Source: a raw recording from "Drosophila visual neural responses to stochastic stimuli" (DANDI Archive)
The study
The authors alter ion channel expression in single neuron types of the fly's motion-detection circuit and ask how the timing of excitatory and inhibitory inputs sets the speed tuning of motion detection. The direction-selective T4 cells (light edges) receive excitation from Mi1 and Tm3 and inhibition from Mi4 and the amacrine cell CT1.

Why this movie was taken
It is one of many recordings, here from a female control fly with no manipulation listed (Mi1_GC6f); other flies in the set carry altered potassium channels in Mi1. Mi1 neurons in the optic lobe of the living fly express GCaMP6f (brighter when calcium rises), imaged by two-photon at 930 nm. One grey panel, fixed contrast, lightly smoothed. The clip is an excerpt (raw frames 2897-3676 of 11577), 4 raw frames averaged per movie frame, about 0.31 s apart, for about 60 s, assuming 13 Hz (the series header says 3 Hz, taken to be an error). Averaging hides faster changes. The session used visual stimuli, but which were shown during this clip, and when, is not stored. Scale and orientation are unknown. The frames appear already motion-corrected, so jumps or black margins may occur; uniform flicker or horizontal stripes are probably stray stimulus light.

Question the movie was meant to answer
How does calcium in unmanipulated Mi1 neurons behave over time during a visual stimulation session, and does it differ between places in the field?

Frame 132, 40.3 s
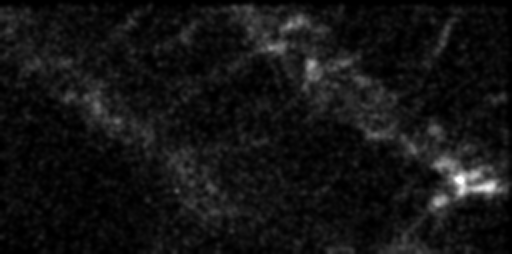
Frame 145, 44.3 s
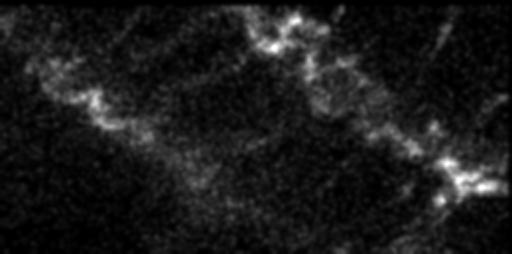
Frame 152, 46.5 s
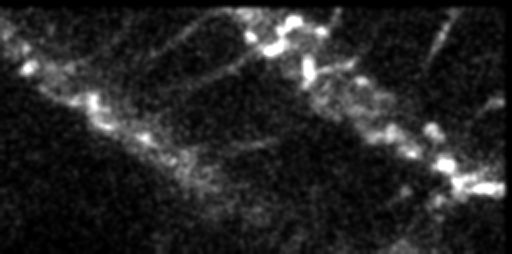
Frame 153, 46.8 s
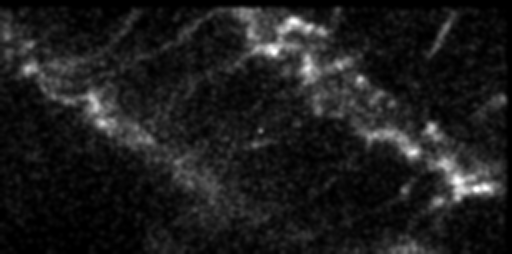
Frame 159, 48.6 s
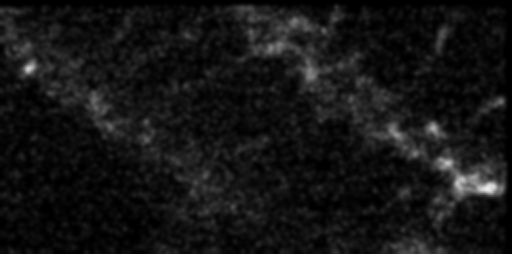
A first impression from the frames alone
One branched arbor switches to a bright state for about 10 s, out of step with the rest of the field. Seen: the arbor flares at 40.0-40.3 s in a quiet spell while most of both bands stays dim. It remains bright at 40.9, 42.5 and 44.3 s, through the next bout, and at 48.6-49.2 s, and has gone by 51.1 s. During the bout it still dims and recovers with its neighbours (46.8 s), so the shared modulation seems to ride on a raised local level. Established: Mi1 is expected to follow brightness in its own column, and GCaMP6f decays far faster than 10 s. Inference: this could be a sustained plateau in one or two Mi1 cells, slow calcium handling or damage, a bright feature held in one receptive field, or a non-Mi1 cell labelled by the driver. The duration is close to one bout cycle, so a stimulus epoch is also possible.

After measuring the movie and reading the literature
One fly visual neuron stays bright ten seconds
In one recording of a living fly's visual system, one branched structure (probably a single Mi1 neuron) once became about four times brighter for roughly ten seconds while its visible neighbours kept their usual rhythm, and whether the visual stimulus or the cell itself caused this is untested.

What caused this event is untested: the stimulus log and the other raw frames are not available. What follows is one event in one of six movies.

Mi1 neurons carry brightness signals from single columns to the motion-detecting T4 cells. In this control fly the labelled processes brighten together in bouts with a 9.9 s period, about 4.75 s on. At 39.8-40.1 s, in the quiet part, one branched arbor at the field edge, its knob, a thin process and a spot on the line of the fainter band rise within about a frame. The arbor goes from 121 to 480 raw units and the knob from 57 to 298. Neighbouring structures stay within 0.6 standard deviations of the common signal, the arbor rises 10-14. Stem, right branch and process half-fall at 50.1-50.5 s, knob and spot near 48.7 s. Of 346 blocks, 12 stay high for at least 5 s, and all 12 form this one cluster.

Averaging four raw frames blurs the onset by about 0.3 s but cannot build a 10 s step. Motion correction could hide a lateral jump, yet neighbour position, sharpness and shape match other quiet spells. A purely axial change limited to this cell remains possible without a structural marker; the arbor's pattern did change (r 0.68-0.75 with earlier quiet spells), as expected from either one cell lighting up among several or new tissue entering focus. The excerpt hides recurrence outside its 60 s, and the frame edge hides columns on one side. All seconds depend on the assumed 13 Hz.

The first reader's view that bouts ride on the plateau holds for fast fluctuations only; the slow increment is undetected in arbor, knob and spot but present in process and haze, and the decline of the plateau leaves this undecided. My own earlier point, a larger response afterwards, failed its control: other blocks grew as well, and the arbor's share was ordinary.

The nearest paper opened, PMC13211874, shows that Mi1 sustains a plateau while light stays on, and Mi1 arbors map to single columns (PMC5435463). A held bright feature would therefore make the event ordinary; the duration near one cycle favours it, and the off-phase timing and quiet visible neighbours speak against it. Activity not driven by the stimulus, including altered calcium handling or reversible damage, fits too but has no positive test.

Five other movies show no comparable run, the longest 4.9 s against 10.5 s. The source paper could not be read, so novelty rests on the record and on limited searches. I keep the observation, and leave the cause open.

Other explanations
1. Bright feature held in the receptive field (about 35%). For: Mi1 holds a sustained plateau during a light flash that ends at light offset (PMC13211874); duration about 10.4 s is close to one 9.9 s cycle; columns on one side are outside the frame. Against: adjacent visible structures unchanged, start and end off the bout edges, happens in 1 of about 6 cycles. No test possible without the log.
2. Focus or tissue movement (about 10%). For: event pattern within the arbor correlates only 0.68-0.75 with earlier quiet spells, which agree with each other at 0.97-0.98, and after the event the pattern stays partly changed (0.85-0.90); no structural channel. Against: neighbour shape, sharpness and position indistinguishable from other quiet spells; two layers switch together.
3. Damage or altered calcium handling (part of the 40%). For: abrupt, one cell. Against: reverses by 51 s and joins the next bout with a response in the usual range. Later frames unavailable.
4. Non-Mi1 cell (about 12%). Layered shape suits Mi1, not diagnostic.
5. Slow indicator kinetics (below 3%). Main fall takes under a second and neighbours follow 5 s bouts.
6. Stray light or display (below 1%). Flat background, unclipped knob, process and spot.

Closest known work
Nearest: PMC13211874 (passages opened). Same cell type and indicator, sustained Mi1 plateau while light is on. Left as new here: only that 1 cell-sized unit is raised while its visible neighbours are not, without known stimulus; if a local light feature was shown, nothing new remains.
PMC8891015 (passages opened): Mi1 membrane potential follows luminance in its receptive field; no isolated slow events.
PMC5435463 (passages opened): Mi1 arbors map to single columns; anatomy only.
PMC6079023 (passages opened): Mi1 calcium falls on optogenetic L1 stimulation; no plateau.
PMC10168698 (passages opened): walk-related activity incl. optic lobe components, population level.
PMC7485980 (passages opened): serotonin modulation of L2, receptor expression in Mi1; not this event.
PMC13643278 (opened for the terms Mi1, plateau, bistab; no match).
PMC11452489 (abstract only): plateau depolarizations in cultured neurons, not fly.

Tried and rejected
Enhanced response after the event: withdrawn, other blocks rose too and the arbor's ratio to them is ordinary. Clipping as the source: knob unclipped, process and spot far below the limit. Shift and blur: none measurable. A match in the eagDN movie: image shifts and margins. Occlusion of the bout response by the plateau: undecided; block-wise the event/other increment ratio is 0.31 in that bout against 0.66-0.97 before, but the declining plateau biases it. Onset order between compartments: at or below one frame, not interpreted.

